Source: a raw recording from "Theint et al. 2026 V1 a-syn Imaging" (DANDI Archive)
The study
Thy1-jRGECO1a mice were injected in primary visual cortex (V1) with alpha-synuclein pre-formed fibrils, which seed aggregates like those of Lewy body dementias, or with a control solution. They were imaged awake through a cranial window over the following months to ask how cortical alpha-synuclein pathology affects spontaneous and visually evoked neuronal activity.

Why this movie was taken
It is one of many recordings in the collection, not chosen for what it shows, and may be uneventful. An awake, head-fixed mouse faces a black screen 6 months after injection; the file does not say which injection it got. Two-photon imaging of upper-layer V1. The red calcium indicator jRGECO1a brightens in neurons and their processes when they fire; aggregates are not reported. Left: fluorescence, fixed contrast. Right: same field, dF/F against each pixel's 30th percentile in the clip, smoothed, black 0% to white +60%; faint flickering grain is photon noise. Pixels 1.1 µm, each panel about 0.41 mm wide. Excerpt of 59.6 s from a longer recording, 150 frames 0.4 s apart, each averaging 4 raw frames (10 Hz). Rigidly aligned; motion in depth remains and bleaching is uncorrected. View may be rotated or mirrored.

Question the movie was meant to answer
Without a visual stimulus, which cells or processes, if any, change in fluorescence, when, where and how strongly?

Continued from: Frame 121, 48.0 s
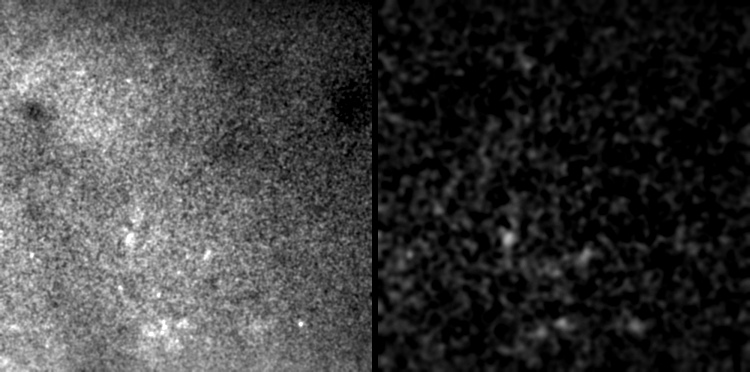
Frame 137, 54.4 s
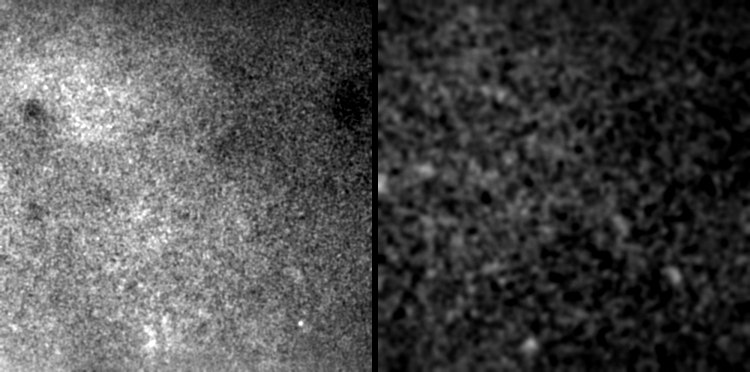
The neuropil falls quiet and then brightens broadly, while a few known sites fire again one at a time. The site below the field's centre keeps fading in place through 48.4 and 48.8 s and is nearly lost by 49.2 s, a tail of more than a second that supports a real calcium transient at 47.6 s. dF/F stays very dark to 50.0 s, rises faintly at 51.2 s and sinks again by 52.4 s.

Against that dark background, a spot beside the lower-left cluster brightens moderately at 52.4 s in both fluorescence and dF/F, and a weaker, more diffuse patch remains at 53.2 s. It is the lower-central site active at 8.0, 17.6 and 20.4 s, so a short burst in a recurrently active pyramidal soma or dendrite is plausible. On the left, a spot belonging to the row seen at 22.4 s brightens at 51.6 s and more strongly at 53.6 s, again briefly.

By 54.4 s the neuropil is raised across most of the field, about 9–12% above baseline on the left and 5% on the right. Shared calcium entry into dendrites and axons could do this, and the vessel shadows and fixed bright spots show no change beyond noise. A few compact sites at the left edge, lower right and lower-left cluster are too new to call firing.

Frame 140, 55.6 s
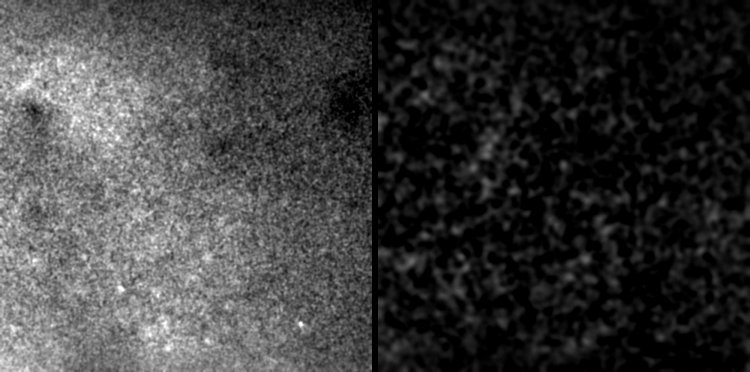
The neuropil's broad rise peaks at 54.8 s and fades in two steps, as shared calcium entry into many dendrites and axons followed by clearance would produce. Every region stands 10–14% above baseline at 54.8 s, 6–8% at 55.2 s and 1–3% at 55.6 s, roughly halving per 0.4 s, while the fixed bright spots and vessel shadows give no consistent sign of a change in depth.

During the fall, an oblique row of patches in the left-central tissue suggests a dendrite or a few neighbouring processes admitting calcium. Brighter patches extend it to roughly 65–70 µm at 55.2 s, and a faint residue remains at 55.6 s. Below the field's centre the recurrent site, already weakly raised at 54.8 s, brightens strongly at 55.2 s and keeps a trace at 55.6 s. Its repeated firing in one place favours short bursts in a small soma or thick dendrite.

The left-edge site strengthens at 54.8 s to near the +60% ceiling and is nearly gone at 55.2 s, and a pair of spots near the centre lights up at 54.8 s and dims at 55.2 s. The lower-right and lower-left cluster candidates from 54.4 s are weaker at 54.8 s and gone by 55.6 s; such brevity does not rule out firing.

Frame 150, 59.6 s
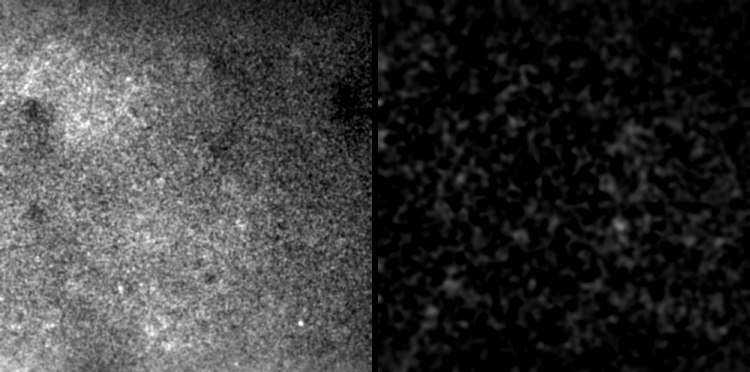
A few neurons or thick processes probably fire briefly, one or a few at a time, and the cortex ends quiet. A compact site in the lower-left cluster, the one raised at 54.4 s, brightens at 56.0 s, holds at 56.4 s while the neuropil is very dark, and is lost by 56.8 s. Two bright frames against a falling background support a short burst.

The neuropil then brightens weakly in the lower tissue around 57.2 s and, at 58.4 s, across the field by 4–9%, before returning to baseline by 58.8 s, which the fast sensor kinetics of this mouse line allow. At that peak the recurrent site below the field's centre fires again, fading to a trace at 58.8 s; another site lights up near the right edge for one frame, and the lower-edge site active at 18.8 and 20.8 s rises weakly. A weaker site left of centre outlasts the peak as a broader patch, so a transient is plausible.

A modest spot right of centre, the place that brightened at 51.6 s, is clearest at 59.2 s and still visible at 59.6 s. Spontaneous activity here was sparse and often returned to the same places, with brief field-wide neuropil rises but no sustained synchrony among cells.

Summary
In awake V1, spikes or synaptic input open calcium channels in neurons, jRGECO1a brightens as it binds the calcium, and pumps and buffers then clear it. Here activity was sparse. Most of the labelled tissue was a diffuse neuropil of dendrites and axons, in which compact sites about 10–15 µm across, probably small pyramidal somata or cross-cut dendrites, brightened for about a second or less. Such brevity suits the sensor: in Thy1-jRGECO1a mice its signal halves in 110–180 ms (PMC6181368).

The best-supported cell sits below the field's centre and brightened repeatedly in one place (2.4, 16.0, 17.2, 20.0–21.6, 47.6, 55.2 and 58.4 s), with a tail of over a second after 47.6 s. Other sites rose and faded in steps at 8.0, 10.0, 18.8, 20.8, 26.4 and 44.8 s. Elongated or row-like processes, perhaps dendrites, lit up at 22.0–23.2 and 32.8–33.6 s.

The neuropil brightened broadly several times, notably around 7, 25.6, 42, 47.6, 54.8 and 58.4 s, and cleared over about 0.4–1.2 s. Vessel shadows and fixed bright spots stayed steady within noise, so shared calcium entry is the simpler reading, though small depth shifts remain possible. The field ended quiet.

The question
Without a visual stimulus, scattered compact sites brightened, mostly one or a few at a time, by about 25% up to the +60% ceiling, and several returned to the same place. Activity was denser in the first 29 s than from about 30 to 47 s. The neuropil rose across the whole field by roughly 5–14%, and by 22% on the left against 11–12% on the right at 25.6 s. Whether those rises follow arousal, movement or visual-circuit input cannot be read here. Spots bright in a single frame, such as those at 5.2 s and some at 25.6 s, remain less certain. No sustained synchronous firing of cells was clear. Spike rates cannot be given, and without the injection type or a comparison group, nothing follows about alpha-synuclein.

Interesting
First, one site below the field's centre was active in at least seven episodes, with a long gap between 22 and 47 s. It is probably one neuron or dendrite; I am fairly confident in the location and moderately in the firing. Fast volumetric imaging with a calcium-insensitive green marker would show its shape and exclude refocusing.

Second, the broad neuropil rises appear within 0.4 s and clear in steps while the fixed structures hold still. A shared input, perhaps tied to arousal or movement, could drive them. Confidence is moderate for activity and low for its cause. Recording running, pupil size and a green reference simultaneously would test it, and blood-volume imaging would check for vascular effects.

Third, a small lower-right spot stays bright in every frame, with no matching transients. It could be indicator trapped in lysosomes, as seen in these mouse lines, lipofuscin or a brightly labelled process. Its stability is certain, its identity is not. Emission spectra, lifetime imaging and LAMP1 staining of the same site would distinguish these.

